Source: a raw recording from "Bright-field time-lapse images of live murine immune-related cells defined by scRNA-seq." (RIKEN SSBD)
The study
The depositors filmed single live mouse cells without labels, then isolated each with an automated cell picker and profiled it by single-cell RNA sequencing, which gave its type. One set covers three cell lines (T cell, leukemia, hematopoietic progenitor); the other covers primary peripheral blood mononuclear cells (CD4+ T, CD8+ T and B cells).

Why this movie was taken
It is one of many recordings in a collection pairing live-cell images with sequencing-defined types, and was not chosen for any event. It shows one primary blood B cell. No treatment, stimulus or control is recorded; medium, temperature and substrate are unknown. Imaging is greyscale bright field, one focal plane, 20x objective; brightness is optical contrast and depends on focus, not a reporter. There are 30 frames, 1 min apart, 0 to 29 min. The 32 x 32 µm crop (0.08 µm per pixel as shown, enlarged 4x from 0.32 µm pixels) appears to be re-centred on the cell in each frame (inferred), so travel cannot be measured. Contrast is fixed; no frames were dropped or averaged. Any other object in view is of unknown identity.

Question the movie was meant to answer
No movie-specific question is recorded. What can be seen of the cell's outline, size, internal texture and surroundings over 29 min, and does any of it change?

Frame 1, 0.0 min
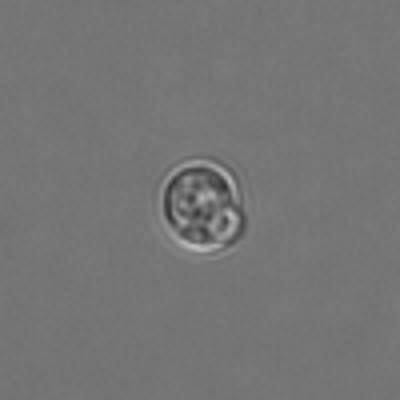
This is a primary mouse B cell from blood, a lymphocyte whose job is to circulate and survey for antigen with its surface B-cell receptor. In a resting B cell, a large nucleus of mostly condensed chromatin nearly fills the cell, leaving a thin rim of cytoplasm with few mitochondria. Beneath the membrane, an actin-myosin cortex, linked to the membrane by ezrin-family proteins, keeps the cell round; local loss of that linkage lets internal pressure push out a bleb. With no stimulus recorded, the movie probes only how this cell holds or changes its shape and texture over half an hour, before its identity is read from its RNA.

The cell now looks small, rounded and unpolarized, about 6 to 7 µm across, which fits a resting lymphocyte rather than an enlarged, activated blast. Its edge is smooth and sharp, suggesting an intact membrane, and the mottled interior probably combines chromatin clumps with overlying organelles. One side carries a rounded lobe about 3 µm wide, with a pale ring around a darker centre and contrast opposite to the body's. The lobe could be a bleb, a swollen vacuole pressing outward, or an attached vesicle or platelet. One frame cannot separate these, nor tell early injury from health; whether the lobe retracts, grows or detaches will help.

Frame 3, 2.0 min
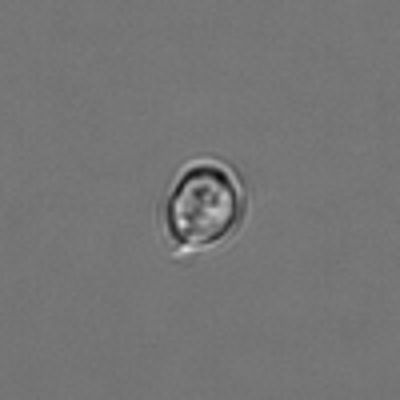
The B cell is actively remodelling its surface and becoming polarized, so it is not simply holding a passive sphere. The 3 µm lobe is gone within the first minute, and a small, ragged projection stands at a different place on the margin. By 2 min the body is an oval tapering toward a thin, pointed tail about 1 to 2 µm long, with a broad, smooth end opposite.

The faint background pattern shifts with each re-centring, so movement can be read against it. As the lobe vanished, that edge came in by about 1.4 µm while the far side stayed put. This fits a bleb pulled back as actin and myosin reassemble beneath its membrane, which takes 1 to 2 min in other cells [PMC4632591]. It argues against a stable vacuole, but rolling or detachment of an attached particle remains possible. In migrating lymphocytes, myosin contraction gathers a rear uropod, sometimes drawn out into a retraction fibre where it sticks to the substrate. The tail could be one of these, but the cell's centre has moved only about 0.5 µm, so it is not trailing behind a travelling cell. The coarser interior and heavier rim may partly reflect a focus change, so they are weak evidence of reorganization inside.

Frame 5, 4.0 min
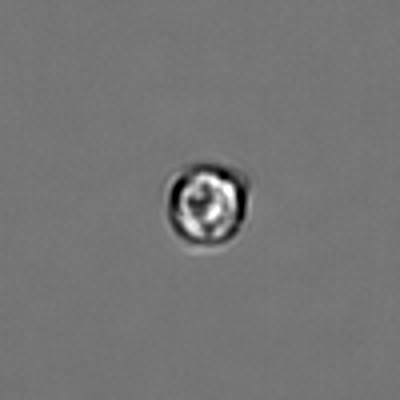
The B cell does not keep its polarity: it stretches, then rounds up within two minutes. By 3 min the tail is gone and the body is an oval about 7 by 5.5 µm, with a shallow notch on one flank below its narrower end. By 4 min it is nearly round, a little over 6 µm across, with only a faint bump on its margin.

The tail's brief life weakens the earlier uropod reading, since a migrating lymphocyte usually keeps its rear for longer; a short-lived retraction fibre or protrusion fits better. The notch could be a local band of actin-myosin contraction or the neck of a broad bleb. Rounding probably follows when cortical tension becomes even again, though an elongated cell tipped on end would also look round. The darker rim and stronger internal contrast fit a taller cell or a focus shift, so they do not show chromatin condensation.

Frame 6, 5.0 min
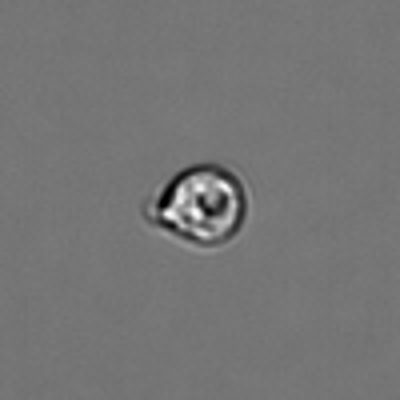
The B cell breaks symmetry again within a minute, so the rounding at 4 min was a pause and the shape cycle continues. The body is now a teardrop about 7 µm long with a smooth, broad end. It narrows to a point bearing a faint, rounded knob roughly 1 µm wide, which could be a small bleb, a tail tip or an attached vesicle.

A second taper within three minutes shows that the cell keeps trying to polarize, but the taper does not behave like a uropod. Against the fixed background the whole cell shifts about 2 µm in the direction of the point, and the broad end follows it. A rear would be left behind, so the point is either leading, as a protrusion, or being reeled toward a place where it sticks. Rolling of the whole cell is also possible. The dark, crescent-shaped feature now lies toward the broad end, with bright spots between it and the tip. In migrating lymphocytes the nucleus sits forward and many organelles gather behind, the reverse of this arrangement if the point leads, and rolling alone could produce it.

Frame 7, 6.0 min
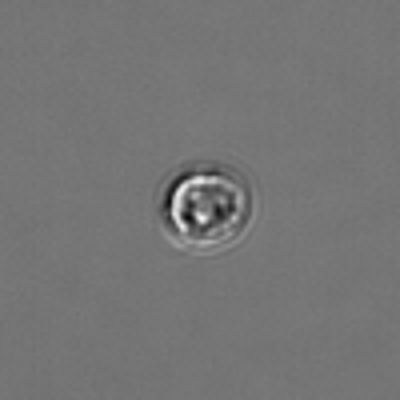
The B cell has lost its polarity again, rounding up within a minute to a nearly circular body about 6 to 7 µm across. The taper and its knob are gone, and no fragment is visible nearby, so the membrane was probably drawn back into the body as cortical tension evened out. Tipping could also have hidden the tip beneath the cell.

This second collapse again weakens the uropod reading: the cell makes brief asymmetries without holding a rear. In migrating lymphocytes, a lasting rear depends on sustained RhoA and myosin activity; here that contraction may be transient, or the cell may adhere too weakly to stabilize it.

The dark crescent has given way to separate dark patches around a bright spot, so the apparent front-to-back arrangement of organelles did not last. The changed rim and fringes indicate a different focal height, perhaps from the cell rolling or lifting, so the new texture is not evidence of chromatin change.

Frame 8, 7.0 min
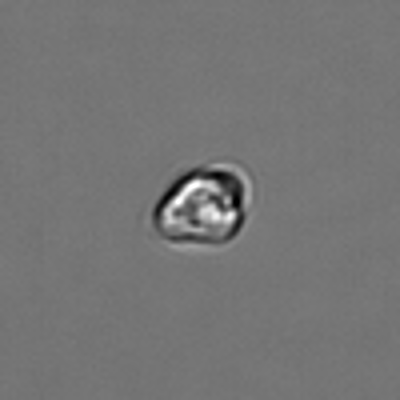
The B cell breaks symmetry a third time, but now at several places at once rather than along one axis. Within a minute the round body becomes an angular form about 7 by 6 µm, with one straight flank, a slightly concave side and rounded corners. A broad shoulder, roughly 3 µm across, stands at one corner above a small notch, and no tail is visible.

The shoulder may be a broad bleb, where the cortex has weakened or detached and cytoplasm has pushed out, with the notch marking its neck. Yet it lies within the outline the cell held a minute earlier, while the rest of the body has shifted about 1 µm away from it. The cell may therefore have drawn its body off and left this part behind, perhaps held to the substrate. Its dark interior and pale outer border differ from the lobe at 0 min, whose pale ring lay inside a dark edge, although focus also differs. Flattened sides suggest uneven actin-myosin tension or patchy adhesion. A cortex that yields at changing sites fits these brief shapes better than repeated attempts to build one stable rear, though a ruffle or a tilted cell remains possible.

The bright interior patch beside the notch may be displaced organelles or a lensing effect. The continuous rim gives no sign of rupture.

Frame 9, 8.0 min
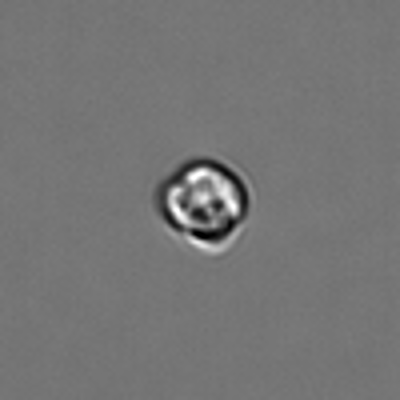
The B cell has recovered a rounder body, about 6.5 to 7 µm across, but still has a broad, shallow cap on one side. The straight and concave flanks from 7 min have filled out, so the uneven cortical tension or patchy adhesion behind them was short-lived.

Against the fixed background the cell has moved nearly 3 µm toward the side that bore the shoulder. The far edge came up by about 3 µm and the shoulder's own edge did not recede, so the body seems to have flowed or rolled into the shoulder rather than pulled it in. The cap now lies on the side being left behind. It spans about 4 µm, with a dark inner band and bright outer border like the earlier shoulder. It may be membrane lagging over a part that still sticks, a shallow bleb, or a thin ruffle. Rolling could also have carried the same bulge round, because one-minute sampling cannot follow it.

Separate dark patches around a bright centre return with the rounder shape, much as at 6 min. They could include the heterochromatin clumps typical of mouse lymphocyte nuclei, but their return suggests that texture follows cell shape and focus rather than progressive nuclear condensation.

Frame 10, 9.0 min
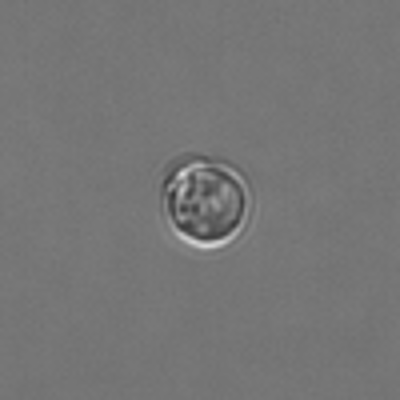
The B cell pulls its main body back to a nearly perfect circle, about 6 to 6.5 µm across, while its margin yields on almost the opposite side. The cap seen at 8 min is gone, and a thin crescent, about 4 µm long and under 1 µm high, now lies along another part of the rim with a small kink at one end. The whole cell has shifted back about 1.5 µm toward the cap's side, and the cap's edge moved outward with it, so the cap was taken up into the advancing body rather than pulled in. The crescent again lies on the side being left. The cortex has probably regained even tension over most of the surface, leaving a shallow bleb, fold or ruffle here. A roll of roughly half a turn within the minute could also have carried the old cap around.

Softer contrast suggests the cell now lies closer to focus, so the bold patches at 8 min were probably exaggerated by defocus, and their link to heterochromatin is weaker than I suggested. Small dark granules gather on the crescent's side, while the rest looks smoother. This could be organelles beside an off-centre nucleus, but one frame cannot establish polarity. The smooth, continuous rim shows no sign of rupture.

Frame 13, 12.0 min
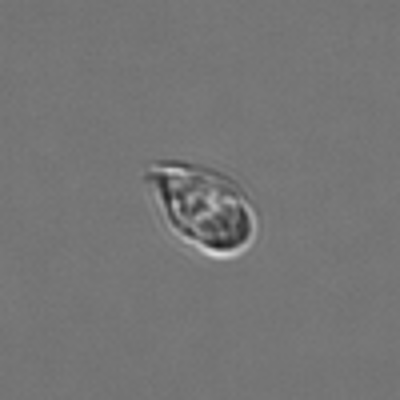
The B cell now holds its asymmetry longer than before, elongating over three minutes instead of rounding up within one. At 10 min a narrow spike stands a little over 2 µm beyond a still-round body, its base running as a ridge over or under the cell. By 11 min the body is a teardrop with a fine tip, and by 12 min it is about 10 µm long and 5 µm wide, probably reshaped at little change in volume.

The spike rises from the side that carried the crescent at 9 min, so that crescent may have been its precursor, as a ruffle or a folded tail, rather than a simple bleb. The overlap at 10 min also supports my caution that a round view can hide a tipped, elongated cell.

Against the fixed background, the edge on the tip's side has moved outward about 3.6 µm since 9 min, and the broad end follows by only about 1.3 µm. The tip is therefore reaching out, not being held while the body withdraws, which speaks against a uropod or a tail stuck in one place. An actin-rich protrusion, or a strand that sweeps until it catches and then pulls the body along, fits better. The shallow notch beside the broad end may mark a contractile band or a bleb neck.

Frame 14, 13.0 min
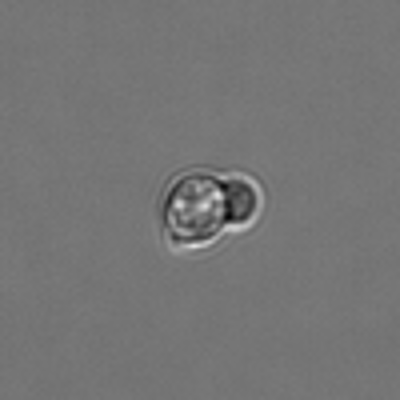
The B cell gives up its long taper and becomes pinched into two parts, so its asymmetry is now dominated by a lobe rather than a tail. Within a minute the fine tip shrinks to a small pointed corner. A rounded lobe, about 3 µm long and 3.5 µm wide, joins a body about 5 µm across through a narrow neck.

The lobe's interior is smoother than the mottled body, which suggests that it holds mostly cytosol while the nucleus and most organelles lie in the body. It sits where the broad end was a minute ago, and its outer edge has hardly moved. A contractile band may therefore have closed at the notch seen at 12 min and squeezed the nucleus out of this end, as the body slid about 2 µm sideways. A pressure-driven bleb could look the same if the body drew back as fast as the bleb filled; in other cells, blebs fill by moving cytoplasm within the cell without a change in total volume [PMC6391022].

The corner and lobe now stand about 130 degrees apart, so they do not mark the two ends of one straight axis. Bleb-driven movement and early injury both remain possible, but the joined outline shows no sign that the lobe is detaching.

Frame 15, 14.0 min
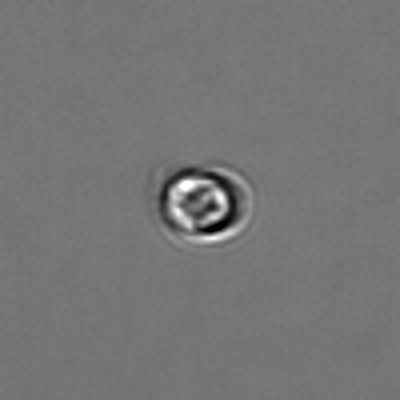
The B cell resolves its large lobe within a minute, erasing the narrow neck and returning to a compact oval about 7 by 6 µm. The small pointed corner is gone too, and no fragment lies nearby, so the lobe was kept rather than shed.

A smooth crescent, a little over 1 µm deep, remains on the side that carried the lobe. Against the fixed background the lobe's outer edge has not come in; it lies about half a micrometre farther out, while the opposite side of the cell has moved about 1.4 µm toward it. So the lobe was probably not pulled back into a stationary body. More likely the neck widened and the nucleus and organelles moved into the lobe's place, as the body does in bleb-driven movement. Roll of the body over a lobe held to the substrate would also fit.

The shallow caps at 8 and 9 min may likewise have been parts the body was leaving or re-entering. Fast recovery argues against progressive injury. The bold rim and bright inner ring mainly reflect focus or cell height, not chromatin change.

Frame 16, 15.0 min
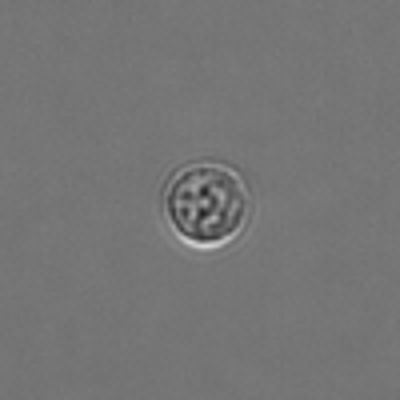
The B cell completes its recovery from the large lobe, rounding up to an almost perfect circle about 6 to 6.5 µm across. The crescent left at 14 min no longer projects, so actin and myosin have probably restored even tension there. The lobe's edge stays in place while the far side comes in by another 1.3 µm, so the body has finished moving into the space the lobe held. A faint pale arc just inside the rim on that side could be its last trace, or a fold of membrane.

A sphere this size would hold roughly the volume of the 10 by 5 µm form at 12 min, supporting shape change without obvious swelling or shrinkage. The same tapered cell standing on end should look narrower, so true rounding is likelier than tipping. The body took a step of about 2 µm toward the lobe over two minutes, but this only returned it to within about 1 µm of where it stood before the taper grew. The lobe did not become a lasting front, so this is an excursion and return rather than migration.

Closer focus reveals dark spots under 1 µm among paler bands. These may be chromatin clumps or mitochondria, and show no sign of the nucleus collapsing into a dense mass.

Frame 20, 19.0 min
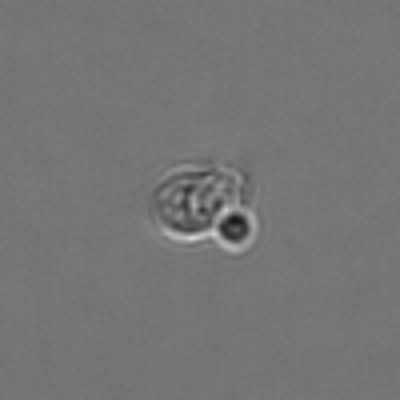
The B cell leaves its round state within a minute and goes through another round of shape change, ending with a distinct spherical bulge. At 16 min a small bump with a dark spot appears on the side that held the last trace of the previous lobe. By 17 min the cell is an oval about 7 µm long, and by 18 min it tapers at one end, with a cleft cutting into one flank.

At 19 min a dark, smooth sphere with a core about 2.5 µm wide sits against the body near where that cleft lay, beside a separate broad shoulder. The sphere lies inside the outline of a minute before, while the far side of the body has drawn away by about 2.6 µm. Uneven cortical contraction may have made the cleft, then pinched off this part as the body moved and it stayed behind; cytosol forced through weakened cortex nearby is the alternative. The dark interior and pale surround resemble the pinched lobe at 13 min, not the lobe at 0 min, whose contrast ran the other way. It is probably largely free of organelles, with its strong contrast enhanced by shape or height. An attached vesicle or outside particle is hard to exclude. The body keeps its mottled interior and shows no obvious collapse, but repeated blebbing keeps early injury possible.

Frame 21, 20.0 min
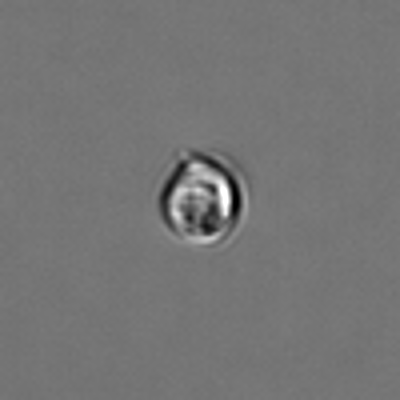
The B cell clears its spherical bulge within a minute and regains a single axis, forming a teardrop about 7.5 by 6.5 µm. No sphere or fragment remains nearby. Against the fixed background the whole body has moved a little over 2 µm back toward the sphere's side and now covers the place where it sat, while the edge there has not come in. The body therefore probably flowed or rolled over the bulge and merged with it, as after the pinched lobe at 13 min, rather than reeling it in. A stably attached outside particle now looks less likely, though one could lie hidden beneath the cell.

The narrow end carries a faint knob under 1 µm wide, much as at 5 min, so it may be a sticky tip, a small bleb or a beginning protrusion. Dark patches gather in a rounded region at the broad end, possibly the nucleus, with smoother material toward the tip. This resembles a migrating lymphocyte's layout, but that arrangement collapsed within a minute before. The rim's reversed contrast indicates a change of focal height, so the bolder texture does not show condensation. The intact outline and quick recovery argue against rupture.

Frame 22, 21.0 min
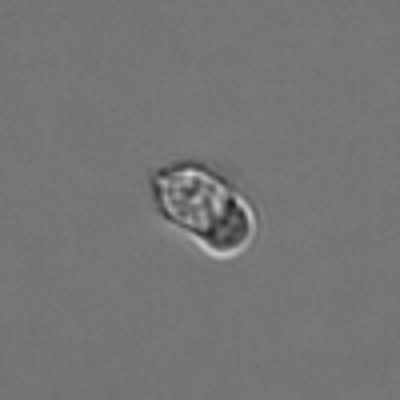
The B cell keeps a single axis this time and extends along it, ending with a broad lobe opposite its pointed corner. Within a minute the teardrop becomes a form about 9 to 10 µm long, with the lobe roughly 4.5 µm wide and 3 µm deep. The likely successor to the knobbed tip remains at the far end, though the axis has turned by about 40 degrees.

The extension comes from the corner's end, where the edge advances about 3 µm, while the lobe's outer edge stays within about half a micrometre of the previous outline. So the lobe looks like the part left in place as the rest of the body moves off behind its point, with a shallow constriction between them. This repeats the taper-and-lobe sequence of 12 to 13 min. Myosin contraction could narrow the waist, and the lobe may be the part that sticks. A bleb filling on this side as the body withdraws is still possible.

The lobe's shallow neck and mottled interior suggest that it keeps organelles, perhaps part of the nucleus, unlike the smoother lobe at 13 min. It lies where the rounded dark region was a minute ago. Its different contrast may mean another height, so some texture may come from overlap. The continuous outline shows no sign of rupture.

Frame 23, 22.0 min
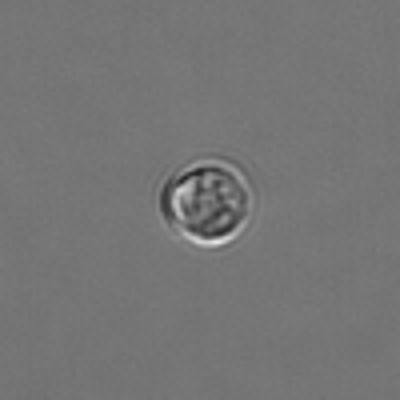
The B cell collapses its long axis within a minute, becoming nearly circular and about 6.5 to 7 µm across. The broad lobe and pointed corner are both gone, and no fragment lies nearby. This completes the taper, lobe and rounding sequence for a second time, after 12 to 15 min. The corner's end has come in by almost 3 µm while the lobe's edge has not receded, so the body moved back into the lobe rather than the lobe being drawn in. The cell seems to reach out along one axis, leave part of itself in place, and then return to it, probably by actin-myosin contraction of the extended end.

A shallow crescent, under 1 µm deep, remains roughly on the old corner's side rather than the lobe's. It may be the shortened tip, a new bleb, or the lobe carried round by rolling. On the former lobe's side, a dark-bordered oval about 2 µm long could be folded membrane or displaced organelles. Much of the interior contrast depends on focus, so it does not show chromatin change.

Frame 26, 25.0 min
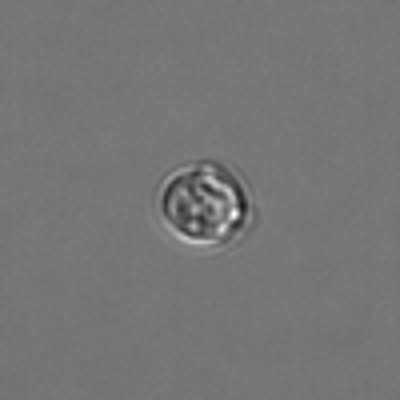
The B cell builds another clear axis, then pulls it in over two minutes, ending nearly round but with an uneven margin. At 23 min it is about 8 by 6 µm. A rounded, mottled part, probably mostly nucleus, fills one end, while a paler, granular extension about 3 µm long occupies the other, with bright spots near the junction. Granules suggest that organelles, not just cytosol, fill this extension, so it looks more like a short uropod or a ruffled protrusion than a fresh bleb. Unlike the earlier lobes, this extension really grows outward, by nearly 2 µm, from a body that stays within about half a micrometre of its place, and by 24 min its edge has come back by about as much. A uropod would trail a moving cell, so a protrusion made and withdrawn on the spot fits better.

By 24 min only a ragged projection remains, about a quarter-turn away, so the cell turned or a new protrusion replaced the old. By 25 min that side carries a scalloped crescent about 1 µm deep. Its beaded inner border fits membrane folding as cortical contraction draws the protrusion back, so some earlier crescents may also have been folds rather than blebs. No detached fragment is visible, and the repeated recovery still argues against progressive injury.

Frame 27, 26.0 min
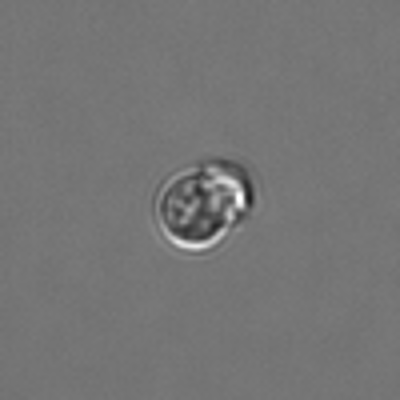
The B cell pushes its margin out again instead of finishing the retraction. The 1 µm crescent from 25 min has grown on the same side into a broad cap, stretching the cell to about 8 by 6.5 µm. My reading of that crescent as a fold made while a protrusion was drawn back now looks less likely; it may have been an early stage of this bulge.

Notches at both ends of the cap, about 5 µm apart, resemble a wide bleb neck, while the rest of the body rounds smoothly, as expected if its cortex stays under even tension. The smooth outer rim over a strong inner band could be membrane lifted off the older cortex, with cytosol filling the gap. A ruffle, or the same bulge rolled into profile, could look similar.

This side has carried a projection since 24 min, so the asymmetry may be lasting longer. The continuous outline shows no rupture.

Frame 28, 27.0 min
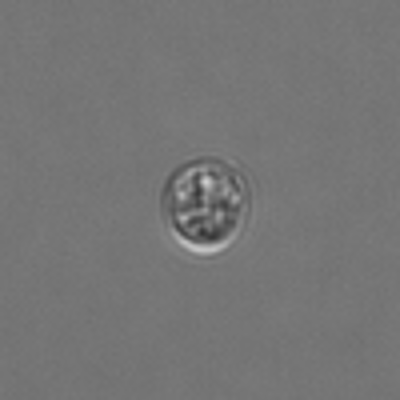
The B cell takes in its broad cap within a minute and returns to a smooth oval about 7 by 6 µm, so the longer-lasting asymmetry I suggested at 26 min did not stabilize. Both notches are gone and no fragment lies nearby. The cap's edge has come in by about 1.5 µm while the far side of the cell has stayed in place, so the bulge was withdrawn into a stationary body and the body did not flow into it. Actin and myosin have probably rebuilt the cortex under the bulge and evened out tension, as in bleb retraction elsewhere [PMC4632591], or a ruffle folded back. The cap could also have rolled over or under the cell.

A thin, smooth band now borders the mottled interior along roughly half of the cell, wider and shallower than the cap. It could be the bleb's cytosol spreading beneath the membrane, but its contrast differs from the opposite rim, so a tilted cell is just as plausible. A small dark oval, about 1 µm long, near the former cap may be a membrane fold or an organelle.

The interior remains finely patchy, with no sign of nuclear collapse, and this further recovery fits reversible cortical remodelling better than progressive injury.

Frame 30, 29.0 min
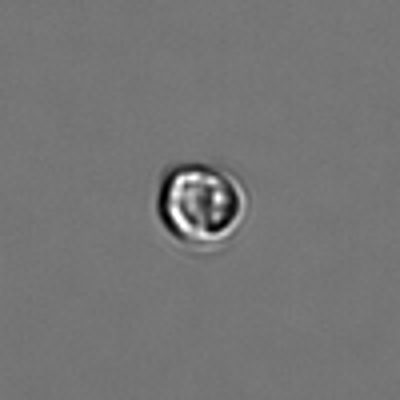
The B cell ends the recording compact, about 6 to 6.5 µm across, but its cortex is still not at rest. At 28 min the oval has rounded up, except for a thin ridge running along one flank to a small, faint corner. This is probably a membrane fold or a low flap seen partly over the body, made as cortical contraction pulled excess surface in. By 29 min ridge and corner are gone with no visible fragment, leaving slightly flattened, angular flanks that suggest uneven tension or patchy contact.

The bold rim and bright inner ring fit a change in focal height, so they show neither nuclear condensation nor a thicker cortex.

Over 29 min the cell made tapers and bulges at changing sites and repeatedly recovered a similar size. That favours reversible actin-myosin remodelling, perhaps failed polarization, over progressive injury. Read against the fixed background, the cell moved about 1.2 µm per minute on average, up to nearly 3 µm, but kept turning back. It never strayed more than about 3 µm from its start and finished only 1.4 µm away, so it is restless in place rather than migrating, perhaps because part of it stays attached. Nothing here shows what drives the activity.

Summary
This blood B cell repeatedly lost and regained a round shape without leaving its place, probably by shifting tension in the actin-myosin cortex beneath its membrane. It began with a 3 µm lobe (0 min) that disappeared within a minute, then formed brief tapers at 2 and 5 min, each followed by rounding. It became angular at 7 min and capped at 8 min, and elongated to about 10 by 5 µm by 12 min. A pinched lobe appeared at 13 min, and the cell was round again by 15 min. A spherical bulge at 19 min gave way to a teardrop at 20 min, a two-ended form at 21 min and rounding at 22 min. An extension at 23 min and a broad cap at 26 min were also withdrawn. The cell ended compact, about 6 to 6.5 µm across, at 29 min. The lobes at 13, 19 and 21 min lay where the cell had just been, and the body then moved back into them; the lobe at 0 min, the extension and the last cap were instead taken into a body that stayed still. This fits reversible remodelling, perhaps failed polarization, better than progressive injury, but the molecules were not seen.

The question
The movie answers most of this. The outline clearly changes: it is lobed at 0 min, angular at 7, drawn out at 12, two-ended at 21 and nearly round at 15, 22 and 29. Lasting size change is not evident, since the cell returns to about 6 to 7 µm when round, although a single plane cannot measure volume. The internal texture changes in appearance, but focal height and cell orientation alter it too, so reorganization of nucleus or organelles is only suggested, best at 23 min. The surroundings look empty, with no lasting neighbour or shed fragment within the crop. Travel can be read after all, because a faint fixed background pattern shifts with each re-centring: steps average 1.2 µm per minute, against about 0.5 µm for two round lymphocytes in other recordings, yet the cell ends 1.4 µm from its start. This assumes the dish held still between frames. Three other B cells from the collection stayed round, so such activity is not shared by every B cell filmed. No treatment or control lets us assign a cause.

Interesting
1. The cell makes short excursions and returns. At 13, 19 and 21 min a lobe stays behind while the body moves off or pinches away, and within one or two minutes the body rejoins it. The lobe may be a point of attachment, or a bleb filling as the body withdraws. Confidence is moderate for the movement and low for attachment. Imaging the contact surface, myosin and membrane every few seconds, with and without myosin inhibition, would test it.

2. Asymmetry rarely lasted beyond a few minutes, and at 5, 12 and 21 min the pointed end moved outward, unlike a trailing uropod. The cell may start polarizing but lack the signal to continue; naive T cells on ICAM-1 need chemokine to polarize and migrate [PMC8024898]. I am fairly sure of the instability, unsure of its cause. Uncropped tracking on ICAM-1 with CXCL13 or CXCL12, against an uncoated surface, would test this.

3. Lobes differed inside: smoother at 13 min, mottled at 21 min. Some may hold mainly cytosol, while others keep organelles or part of the nucleus. Confidence is low because overlap and focus could produce this. Live nuclear, mitochondrial and membrane labels in confocal stacks would separate them, and a viability dye would check for early injury.

